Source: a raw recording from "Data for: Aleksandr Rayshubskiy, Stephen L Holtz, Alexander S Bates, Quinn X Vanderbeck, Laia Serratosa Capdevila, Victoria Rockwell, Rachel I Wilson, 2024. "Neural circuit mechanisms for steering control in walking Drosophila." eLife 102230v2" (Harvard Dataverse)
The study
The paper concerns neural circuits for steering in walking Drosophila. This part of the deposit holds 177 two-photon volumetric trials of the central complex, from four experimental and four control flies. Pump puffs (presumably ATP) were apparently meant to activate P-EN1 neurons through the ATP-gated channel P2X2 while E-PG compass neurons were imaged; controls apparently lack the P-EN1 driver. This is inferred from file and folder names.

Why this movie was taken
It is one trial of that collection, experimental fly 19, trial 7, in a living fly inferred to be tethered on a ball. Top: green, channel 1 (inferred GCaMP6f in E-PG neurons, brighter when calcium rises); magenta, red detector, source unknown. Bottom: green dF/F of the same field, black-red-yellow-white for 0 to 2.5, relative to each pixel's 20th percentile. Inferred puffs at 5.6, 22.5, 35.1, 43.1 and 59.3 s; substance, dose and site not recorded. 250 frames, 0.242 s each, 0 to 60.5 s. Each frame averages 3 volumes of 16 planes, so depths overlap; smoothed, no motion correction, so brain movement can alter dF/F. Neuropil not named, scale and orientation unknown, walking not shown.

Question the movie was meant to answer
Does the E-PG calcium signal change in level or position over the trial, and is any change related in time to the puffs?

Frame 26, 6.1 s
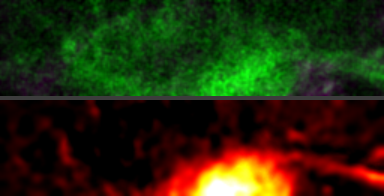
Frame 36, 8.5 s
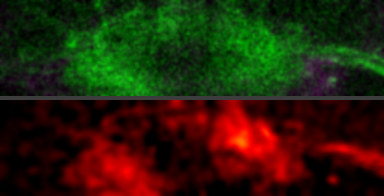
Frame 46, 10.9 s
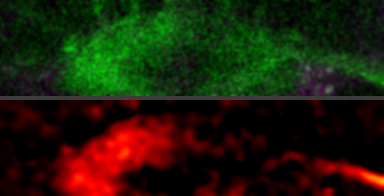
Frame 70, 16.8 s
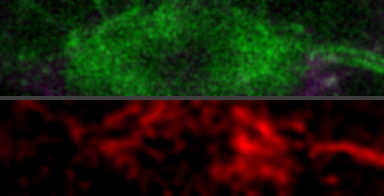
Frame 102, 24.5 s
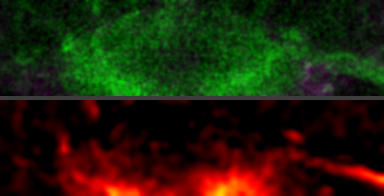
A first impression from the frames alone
Every puff is followed within about a second by a near-saturating E-PG bump at one fixed ring site. The five puffs caught the ring in different states: a bump already in motion, a bump low on the opposite flank, a nearly quiet ring, a descending bump, and a strong opposite-flank bump. Each time the E-PG population ended in the same place, with the other flank near baseline and raw GCaMP brighter. A fixed destination from varied starts looks like an externally imposed anchor. A constant velocity push should give a destination that depends on the start. P-EN1 input from a fixed puff site would explain it, since P-EN activation excites E-PG cells in other work. The first swing began just before its puff, and similar activity occurred at 45.2-45.7 s without a new puff, so one trial is not proof.

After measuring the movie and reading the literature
Drug puffs jump fly compass to one spot
In the three puff trials measured, from two flies, 12 of 13 brief puffs meant to excite turn-sensing neurons were followed within a second by strong compass activity at nearly the same place on its ring, which the paper's own Methods already describe.

E-PG neurons carry the fly's heading as one bump of calcium activity on a ring, and P-EN1 neurons move that bump when the fly turns. The claim was that each of five puffs is followed by a strong bump at one fixed site.

What could not be tested comes first. The pipette was not moved, P-EN1 cells were not imaged and walking is not shown, so the cause cannot be proved from these pixels. Only two experimental flies were available.

The observation holds. All five puffs were followed by a lower-right bump, decoded at 132-152 deg, 0.70-0.96 s later. Random times rarely give such agreement (p = 0.0006), and ten other peaks in the trial scatter. Under a strict brightness criterion four of five puffs pass; the fifth was still rising when the file ended. The brain moves at some puffs, but registered and unregistered data agree. The view can change the angle: without the lowest rows the landing moves by about 20 deg, though it stays clustered. Frame averaging limits timing to about a quarter of a second.

The first reading was too generous about varied starts. Four of the five lay on the left flank, so this trial alone hardly separates a fixed destination from a fixed shift. The bump was also already moving before two of the puffs, and a second bright bump near 45 s had no new puff.

Other movies help. In fly 17, eight of eight puffs gave a large bump and seven landed at 133-149 deg; one lay about 40 deg off. Over 13 puffs, landings scatter 12.5 deg about each trial's mean and offsets from the start 64.7 deg. In two driverless controls, 1 of 15 puffs was followed by a jump, at about chance for that fly. Control fly 02 does not show the lower ring. Control fly 01 has seven of eight non-puff peaks at the same image angle, so agreement in angle between flies means little; timing, size and clustering within a trial carry the case.

The best explanation is a pipette fixed in the protocerebral bridge that excites the same P-EN1 cells, and so the same E-PG wedges, at each puff. The source paper's Methods already say that ATP was puffed there, and that in a given experiment the bump tended to jump to the same location in every trial. The authors timed puffs by hand for large jumps, which probably explains why puffs here mostly caught the bump on the opposite flank (inference). The control comparison is Figure 4B by its caption. The finding is real and already reported; only the numerical comparison of landing with start is left.

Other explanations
1. Constant velocity push (fixed offset). Not well separated in this trial (offset concentration 0.85-0.90); disfavoured by the pooled test and by fly 17 trial 16 (offset concentration 0.32-0.38). About 4%.
2. Brain movement or puff pressure. Against: effect unchanged with and without registration; fly 17 moves 0.7 px rms or less; 1 of 15 control puffs shows it. About 1%.
3. Coincident behavioural turn. Against: random-time tests p about 0.001 or less for bump size in all three experimental trials. For: spontaneous motion, two early swings, ball data absent. About 2% for the set; may contribute to the start of puffs 1 and 2.
4. Favoured site from the cropped oblique view. For: in control fly 01, 7 of 8 peaks outside the puff windows lie at 132-149 deg, the same image angle, so agreement in angle across flies means little. Against: in fly 19 and fly 17 trial 16 the non-puff peaks scatter (concentration 0.39 and 0.07). It cannot give timing or size. About 1% as the whole account.

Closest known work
PMC12279373 (opened): same experiment, same statement. What is left as new is only a numerical landing-versus-start comparison, which I did not find in the passages read. It cites Green et al. 2019 for the procedure and for PEN1-evoked jumps, and Green et al. 2017; neither appeared in my searches, so not opened. PMC5440168 (not opened, abstract opening only): turn-selective neurons feeding the compass; no fixed-landing test in what I read. PMC10881397 (not opened, abstract opening only): chemogenetic stimulation of compass output populations during navigation; a different question as far as the abstract shows.

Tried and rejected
Motion artefact (registered and unregistered agree). Red patch plotted: no obvious puff-locked rise, small dips with movement; not tested statistically. Repeated frames: none (minimum frame difference 6.5 grey levels). Crop edge and centre choice: change the angle, not the clustering in this trial; in fly 17 trial 12 dropping the lowest rows lowers it from 0.936 to 0.823. Random-time tests. Control fly 02 covers 16 of 24 sectors, none at the bottom, so it cannot test the landing site; its lack of puff-locked brightening counts only for the visible part. One guessed paper id was unrelated.

